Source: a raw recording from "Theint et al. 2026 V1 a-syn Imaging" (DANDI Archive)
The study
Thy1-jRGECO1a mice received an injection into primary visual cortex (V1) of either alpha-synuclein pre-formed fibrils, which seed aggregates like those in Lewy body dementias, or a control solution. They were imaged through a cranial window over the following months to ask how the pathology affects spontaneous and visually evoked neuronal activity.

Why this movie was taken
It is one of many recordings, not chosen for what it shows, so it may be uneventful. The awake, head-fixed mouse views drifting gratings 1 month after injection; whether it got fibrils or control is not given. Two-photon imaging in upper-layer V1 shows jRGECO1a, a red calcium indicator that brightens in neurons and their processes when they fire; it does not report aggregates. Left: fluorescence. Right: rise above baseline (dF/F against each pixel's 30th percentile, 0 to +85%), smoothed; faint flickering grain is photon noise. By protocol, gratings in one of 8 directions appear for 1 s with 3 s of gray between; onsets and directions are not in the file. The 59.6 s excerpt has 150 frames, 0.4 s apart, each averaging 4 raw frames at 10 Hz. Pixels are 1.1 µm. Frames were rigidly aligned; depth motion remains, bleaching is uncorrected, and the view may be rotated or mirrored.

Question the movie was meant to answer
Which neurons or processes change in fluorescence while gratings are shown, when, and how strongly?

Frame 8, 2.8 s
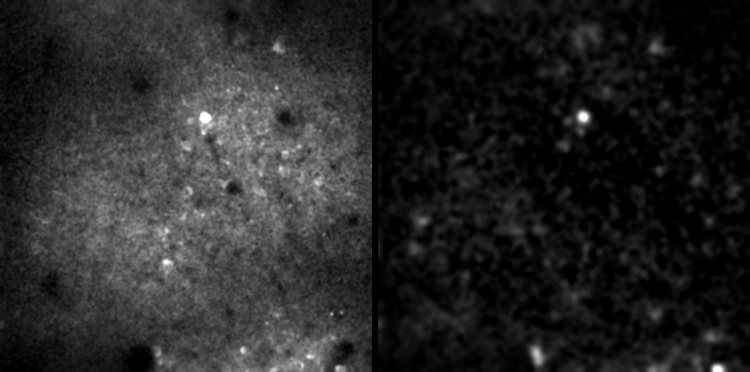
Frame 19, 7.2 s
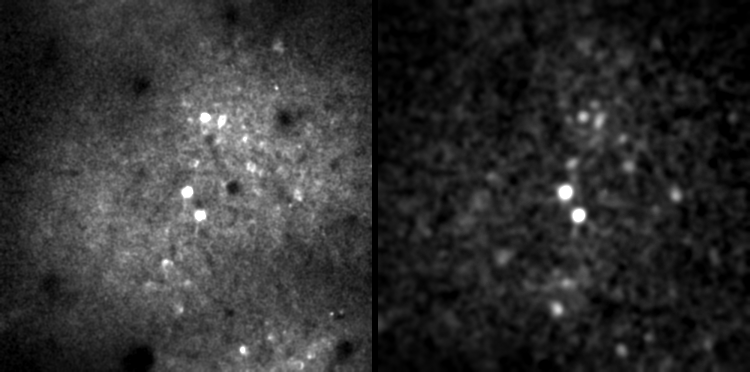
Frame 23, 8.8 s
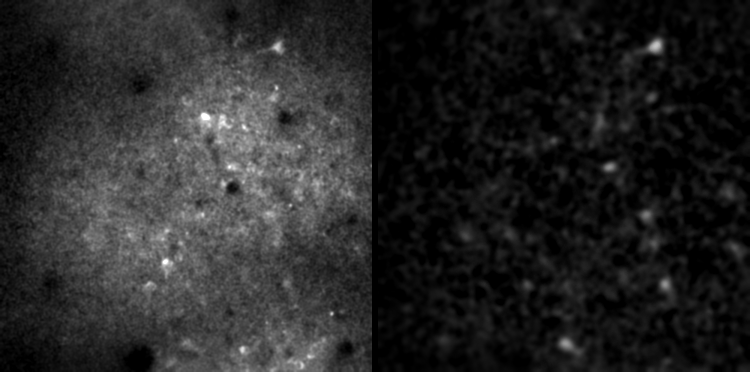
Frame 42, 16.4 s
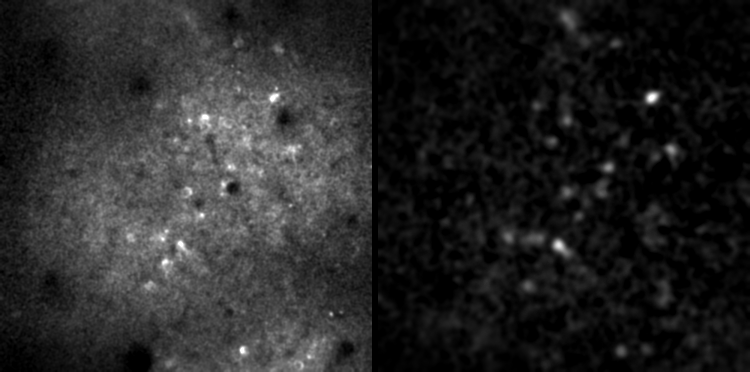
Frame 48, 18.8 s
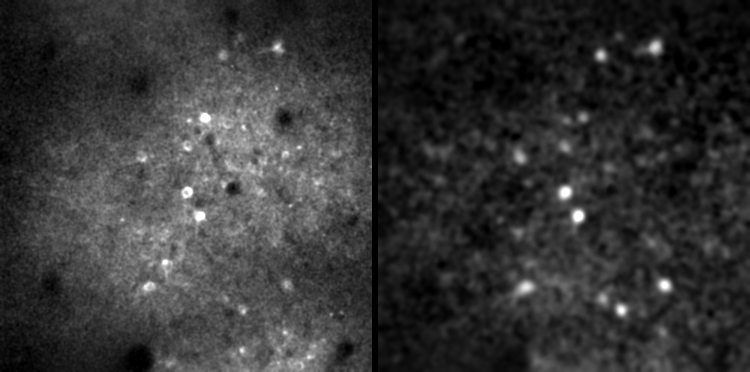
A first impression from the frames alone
Field-wide silences fall at preferred points of the 4 s cycle. The deepest neuropil lows fall near one point of the cycle: 2.8, 6.8, 18.4, 22.8, 27.2, 38.4-38.8, 42.4, 46.8, 50.4-51.2 and 58.4-58.8 s are all about 2.4-3.2 s modulo 4. A second set (8.8, 16.8, 20.8, 25.2, 28.8, 36.8, 40.8 s) lies near 0.8-1.2 s. The notes treated these losses as separate ends of shared input and reported only an average two-peaked rhythm. Phase-locked troughs could be active suppression between onset and offset responses, as surround or feedback inhibition can produce in visual cortex (established in general, inferred here). Time-locked movement or screen light reaching the detector would give the same timing, so the cause is open.

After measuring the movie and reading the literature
Brain background dips follow the visual stimulus cycle
While a mouse watched striped patterns that came every four seconds, the background glow of its visual cortex dipped at two preferred points of each cycle, probably gaps between bursts of visually driven activity, although active silencing could not be ruled out.

Three things the claim needs could not be had: grating onset times, an unstimulated stretch in the same session, and the other 90 s of the recording. The timing of the dips is therefore seen; their cause is not tested.

Upper-layer V1 neuropil, the felt of axons and dendrites between cell bodies, brightens and dims together across this field. Of 21 deep minima, 13 lie at 2.4-3.2 s and 8 at 0.4-1.2 s of the 4 s cycle, and 9 of the 10 deepest are in the later group. Looser limits or no detrending leave a few outside (2 of 20, 7 of 34). None of 5000 shuffles matched the fold, and 31 of 36 tiles bottom at the same phase. Several times on the first reader's list are not deep, and the pattern is chiefly a 2 s rhythm, weak in the first 20 s.

Locking to 4 s appears in 4 of 4 grating movies and 0 of 2 dark-screen movies. The same test finds this movie's fold 60 of 60 times when injected into either dark-screen movie. Those controls are a month later and dimmer. The double trough is seen in this movie only.

An additive light leak is excluded. Lateral movement is not, or barely, locked. Image similarity and sharpness are locked, which activity or depth movement could cause; regression leaves this movie's fold nearly intact but shrinks another's by a third. Vessel areas are unlocked in 3 of 3 holes here, but 1 of 3 in another movie is locked. The averaging blurs timing but was the same for the unlocked dark-screen movies.

Gaps between visually driven rises remain the likelier cause. Lows are nearly as deep in dark-screen sessions, positive-only responses give equal depth, and the indicator decays fast enough. Against this, lows are timed more tightly than positive-only responses predict in 8 of 9 settings, and more tightly than highs at two of three limits; the latter repeats in 0 of 3 other movies. Held-out dips after the peak are weak. Suppression between onset and offset responses fits poorly: peaks are about 1.7 s apart for a 1 s grating. 'Silence' is only partly right: soma counts are average at the late trough phase, yet low in the 15 dimmest frames.

Grating-driven, field-coherent neuropil modulation is established (PMC5519560). The source paper could not be opened. What is left is one movie's double trough, of untested cause.

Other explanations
1. Active suppression at fixed trial phases (about 18%). For: the timing excess over positive-only simulations in 8 of 9 settings and the minima/maxima asymmetry in this movie; dips below the later plateau after the peak in two other mice. Against: the asymmetry is found in 0 of 3 other grating movies; the post-hoc dips (12 of 15 cycles in each of three movies, p=0.01, 0.04, 0.008) weaken when held out: rec_16235872 -2.9±2.2 and -2.7±1.3, rec_16235987 -2.1±1.7 and -1.6±1.1, rec_16236049 -7.1±2.4 and -1.8±2.3, main -0.8±1.7 and -2.6±2.3 after one peak and +0.8±1.4 and +0.8±1.5 after the other.
2. Suppression specifically between onset and offset responses (about 4%, within 1). Gratings last 1 s, but the fold peaks are 1.7 s apart (bootstrap 1.4-2.4), and the deeper trough is in the other, longer interval.
3. Screen light adding to the detector (<2%). Intercept 0.4 counts; modulation is 16.6 counts around dark holes and 8.3 inside, similar in percent (6.4 and 5.8). Hole light is partly out-of-focus tissue, so this excludes an additive leak only.
4. Movement in depth or sideways (about 8%). Lateral shift r ≤0.13; dx p=0.98, dy p=0.051, speed p=0.076. Against my reading: image similarity to the mean (p=0.025, r=-0.43) and sharpness (p<0.0005) are locked, and in rec_16235987 similarity (r=-0.58), sharpness (r=-0.62) and frame-to-frame motion (p=0.0035) are too; activity itself can change these. Regression leaves the main fold nearly intact (-3.4% at 2.8 s) but shrinks rec_16235987 by about a third. Depth motion cannot be measured directly.
5. Blood-volume change (about 3%). Hole areas are not locked in 3 of 3 main-movie vessels (p=0.97, 0.70, 0.15), but 1 of 3 in rec_16235872 is (p=0.002).
6. Laser or gain fluctuation (<2%): absent in 2 of 2 dark-screen movies; some somata change in the opposite direction (a check map).

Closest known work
PMC5519560 (passages opened) is nearest: mouse V1 layer 2/3 neuropil is strongly and reliably modulated by moving gratings, and coherent across the field. Same: widespread grating-driven neuropil modulation. Differs: OGB/GCaMP6s, 600 ms stimuli; the passages read do not describe troughs. Left as new: only the double trough in one movie of four, cause untested.
PMC4537103 (passages opened): a grating flash evokes early and late V1 activation. Differs: not seen with flashes longer than 200 ms, so it does not directly explain a 1 s grating.
PMC6181368 (passages opened): Thy1-jRGECO1a grating responses, half-decay 110-180 ms.
PMC11023696 (passages opened): vasomotion entrained by a 0.25 Hz visual stimulus after training; used as a rival.
PMC11002944 (abstract only): activation and depression of neural and hemodynamic responses in mouse visual cortex; not tested further.

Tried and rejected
The 4 s Rayleigh test of troughs is not significant (p=0.25) because the two sets cancel; the 2 s statistic and a histogram test were used. AR(1) deconvolution gives negative drive at trough phases but on a zero-mean signal, so it cannot separate suppression from absent drive. Post-hoc trough-minus-plateau tests were circular and were replaced by held-out ones. Raw frame numbers did not give one common peak phase across movies, so onsets were not recovered. My first claim that positive-only bumps account for trough timing was narrowed after scanning nine settings.
Processing: the 4-frame average gives exactly ten 0.4 s bins per 4 s cycle; it blurs timing, including peak spacing, but would not create locking in 4 of 4 grating and 0 of 2 dark-screen movies processed alike. The dF/F baseline is not used, only the left panel. Detrending and filtering do not create the fold. The excerpt holds just 15 cycles; whether the rest agrees is unknown.

